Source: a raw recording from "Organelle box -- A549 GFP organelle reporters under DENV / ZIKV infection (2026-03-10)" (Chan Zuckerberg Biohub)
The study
Live A549 human lung adenocarcinoma cells, each well carrying one GFP-tagged organelle marker, were imaged every 6 h in two uninfected wells, one Dengue-infected well and one Zika-infected well.

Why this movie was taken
It is one field of many in a systematic collection, not chosen for what it shows, and may be uneventful. It comes from well D3 (Zika virus; 15 fields with this marker). Left panel: GFP-tagged ACTB, a marker for the actin cytoskeleton, as a spinning-disk maximum projection that may not span the cells' whole depth; gamma 0.7, fixed contrast, and the brightest parts can saturate. Right panel: label-free phase of the same field, one plane, reconstructed from brightfield. No channel reports which cells are infected. There are only 4 frames, at 0, 6, 12 and 18 h after the first; filming began a few hours after virus was added, at an unstated dose. Cells can move, divide or detach unseen between frames. Scale is 0.353 µm per pixel. Bleaching, drift and focus are not corrected. Fields of one well may overlap and are not independent replicates.

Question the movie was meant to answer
Do the GFP-ACTB signal, cell shape and cell number change over 18 h in a Zika-infected well, and if so, how, compared with the uninfected wells?

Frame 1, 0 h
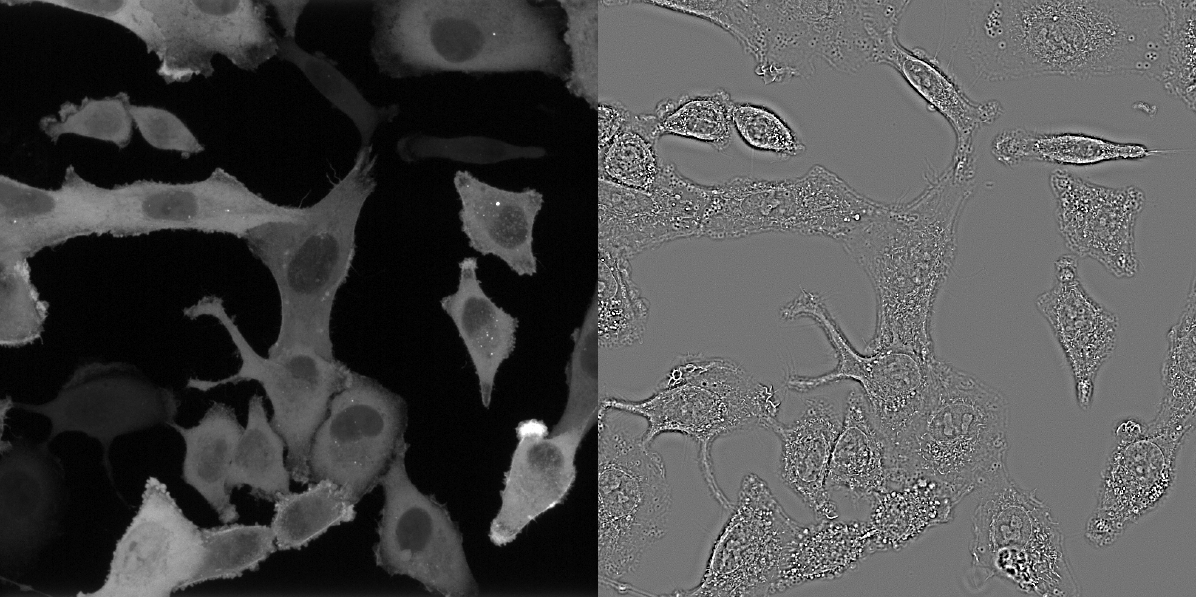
These A549 lung carcinoma cells are attached, spread and migratory, building their edges from actin that cycles between soluble monomers and filaments. Filament assembly pushes out ruffles and spikes, while cortical actin and myosin hold shape and pull the rear forward. GFP-ACTB reports both pools. Here it is mostly a diffuse cytoplasmic haze that dims over nuclei, with enrichment at ruffled, spiky margins and few obvious stress fibres, suggesting a large unpolymerised or finely meshed pool. One cell concentrates actin in a very bright cap at one end, probably a dense ruffle or retracting edge. Another extends a forked process, and fine fibres at the tip of a long central cell look like retraction fibres. Expression varies widely: some well-spread cells are barely labelled, so a dim cell need not be a sick one.

Zika replicates on remodelled ER membranes, and in other work infection reorganises the cytoskeleton and can cause vacuolation, rounding and death, generally over a day or more. A few hours after virus addition, most cells here still look intact. One cell has a cluster of large, high-contrast inclusions beside its nucleus, possibly vacuoles or engulfed material, but nothing identifies it as infected. The open space around these cells leaves room to migrate and divide, giving a baseline for later change.

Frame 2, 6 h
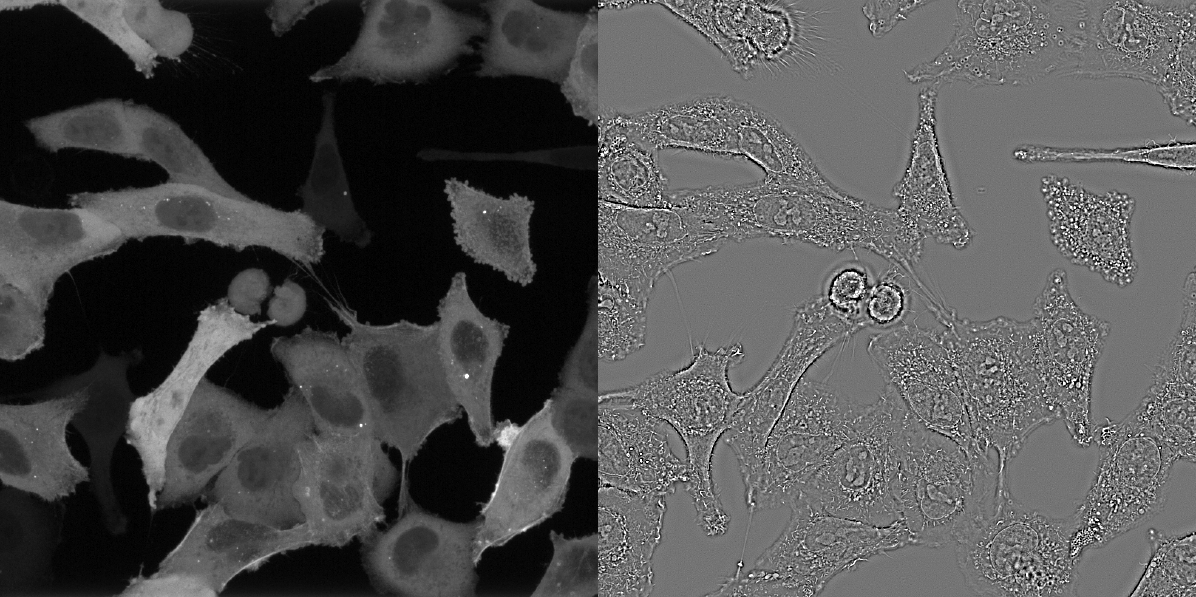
These cells are still migrating and dividing, with no widespread collapse of the actin cytoskeleton. Two small, round cells of matching size and GFP-ACTB level now sit side by side, most likely daughters in late cytokinesis: a mitotic cell contracts its cortex and reduces adhesion to round up, then a contractile ring splits it. Paired dying cells are less likely, as neither shows blebs or fragments. A second division may have passed unseen: the one very bright cell with GFP-ACTB in its nucleus at 0 h is now matched by two equally bright cells, one elongated and one at the bottom edge, with a thin strand spanning the gap between them. Migration from outside the field could also explain the second cell. Another cell, at the top edge, is rounded with fine fibres radiating from it, which fits either mitotic rounding or detachment.

The long central cell and its neighbour have pulled apart, leaving taut, actin-rich strands between them, probably retraction fibres held by residual adhesions while myosin draws the cell bodies away. Below, cells have packed into a tighter, overlapping group. The bright actin cap is much reduced, favouring a transient ruffle or retracting edge. Two upper cells have lobed nuclei, common in aneuploid cancer lines, so no infection-specific change is evident yet.

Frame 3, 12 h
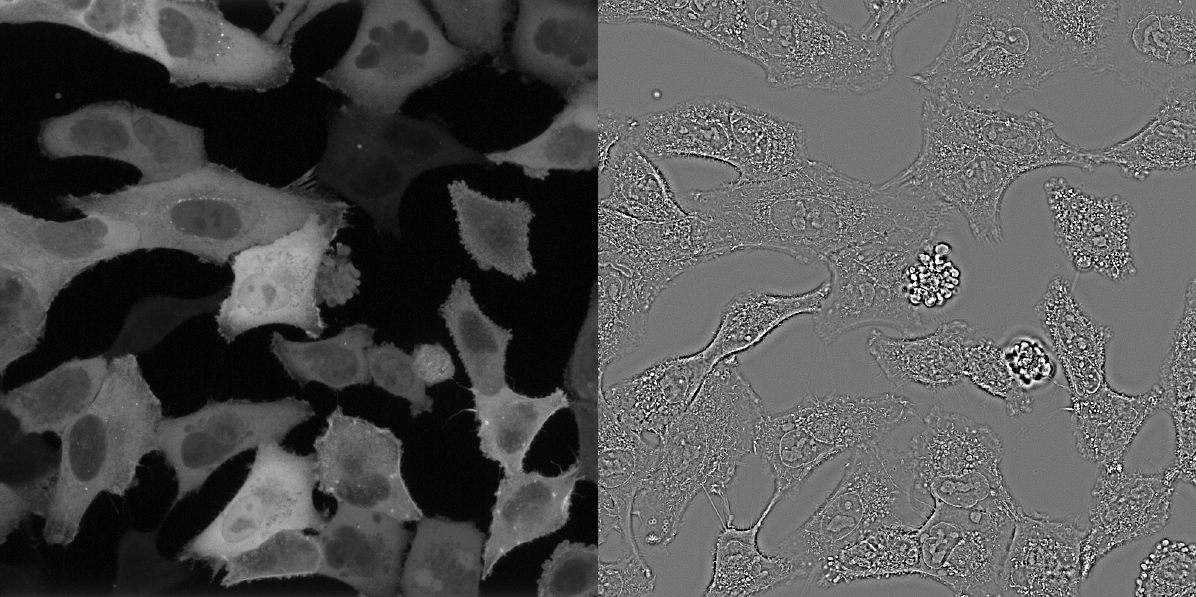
At least two cells are now dying, while most of their neighbours keep migrating and holding normal actin-rich edges. The dying cells have contracted into grape-like clusters of high-contrast blebs that still contain GFP-ACTB, as expected when actomyosin squeezes the cortex and membrane bulges where it detaches, probably in apoptosis. They may be the round pair from 6 h, which would weaken my cytokinesis reading; but two small, matching spread cells beside one cluster could equally be those daughters. Zika could kill cells this way, but so could failed division or background death; in other work, interferon signalling spared wild-type A549 cells from Zika-induced death for days after low-dose infection (PMC7349056).

The two very bright cells of 6 h persist and have crawled and spread, so they are not new products of this interval. Both have unusually high nuclear GFP-ACTB that spares the nucleoli, as the bright cell at 0 h did, which supports a shared origin. The packed group has loosened, and the rounded cell at the top edge is replaced by spread cells, favouring mitosis over detachment. The upper cell with the lobed nucleus keeps it; a nuclear outline and nucleoli fill the lobes, favouring a multilobed nucleus over vacuoles, and a neighbour's nucleus is lobed too.

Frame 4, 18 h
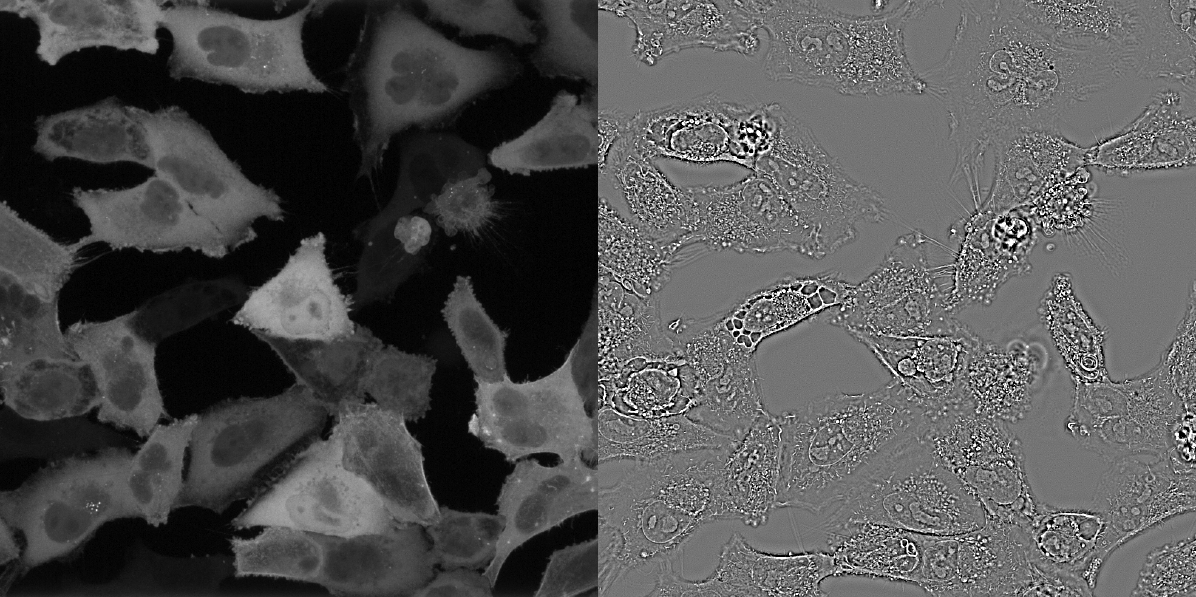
Several cells have now filled with large vacuoles, the first change here that resembles a Zika effect. In one barely labelled, elongated cell, smooth at 12 h, clear compartments about 3–6 µm across crowd both ends of the cell; others carry them in a ring around the nucleus. GFP-ACTB is reduced or excluded where these spaces can be resolved, so they are probably membrane-bound and displace the cytoplasm. In other work, Zika makes ER-derived vacuoles swell before a paraptosis-like death (PMC6971992), but stress or macropinocytosis can look similar. Three uninfected fields show no cells like these at 18 h, whereas two more fields from the Zika well contain some with clearings around the nucleus, so infection is a plausible cause, though nothing marks these cells as infected.

Actin has not collapsed: even vacuolated cells stay attached, and most neighbours keep spiky margins. One cell, probably the spiky diamond-shaped one from 12 h, has contracted, leaving radiating retraction fibres; its rough, blebbed outline favours early death over the smooth rounding of mitosis. Of the two blebbing clusters, one has left its place, and only faint, out-of-focus round remnants sit where the other was, probably lifting off. A compact, GFP-positive round body now lies on or inside a dim cell, perhaps an engulfed corpse. The lobed nucleus persists.

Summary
These A549 cells migrate by assembling actin at their edges while actomyosin contracts the cortex and pulls the rear forward. Membrane compartments and death programmes can then reshape the cell from within. At 0 h the cells were spread, with diffuse GFP-ACTB and ruffled, spiky margins. By 6 h neighbours had separated, leaving taut actin-rich strands; a round pair suggested division, and two very bright cells joined by a strand, where there had been one, suggested another that passed unseen. At 12 h two cells had contracted into GFP-positive bleb clusters, probably apoptotic. By 18 h several cells had filled with large vacuoles that displace GFP-ACTB, yet stayed attached with their edges largely intact. One other cell had contracted onto retraction fibres with a blebbed outline, probably dying. The system thus kept moving, and probably proliferating, while a minority died or vacuolated. In other work, Zika swells ER-derived vacuoles (PMC6971992), so infection is a plausible cause here, but unproven.

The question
GFP-ACTB shows no general collapse or rearrangement: diffuse signal and spiky margins persist from 0 to 18 h. Median signal in labelled areas falls by about 15%, within the 6–20% fall in three uninfected fields, so it is not a Zika effect. Shape changes continually through migration, with blebbing in two cells at 12 h and vacuolation in several at 18 h, the clearest late change. Cells cover more of the field, rising from about 46% to 64%; the uninfected fields rise from 42–44% to 55–67%. By eye, cell number rises by roughly a third, though migration across the edges prevents a reliable growth rate. Vacuolated cells like these are absent from the three uninfected fields at 18 h, while perinuclear clearings appear in two other fields of the Zika well; no fresh bleb clusters were seen in those uninfected fields either. This makes vacuolation, and perhaps death, candidate Zika effects, but the samples are small, the Zika fields share one well and no marker identifies infected cells.

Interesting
First, vacuoles crowd the ends of one cell and ring the nucleus in others, without loss of attachment. This could mean swollen ER or macropinosomes. I am confident of the vacuoles, not their origin; ER and endosome markers, a fluid-phase dye and viral envelope staining, with counts across all mock and Zika fields, would separate these.

Second, a compact GFP-positive body lies on or inside a barely labelled cell at 18 h, after the 12 h blebbing. The contrast in labelling suggests a corpse from another cell, and engulfment could carry virus between cells. I am moderately sure of its foreign origin, less of uptake; z-stacks, faster imaging and viral RNA staining would test both.

Third, one upper cell keeps a lobed nucleus from 6 to 18 h, with nucleoli inside the lobes, and a neighbour's is lobed at 6 and 12 h. Failed or abnormal division is the likely origin. An uninfected field also holds a cell with a multilobed nucleus from its first frame, so this is probably a trait of the cell line rather than of infection; DNA and lamin staining, with counts in mock wells, would decide.

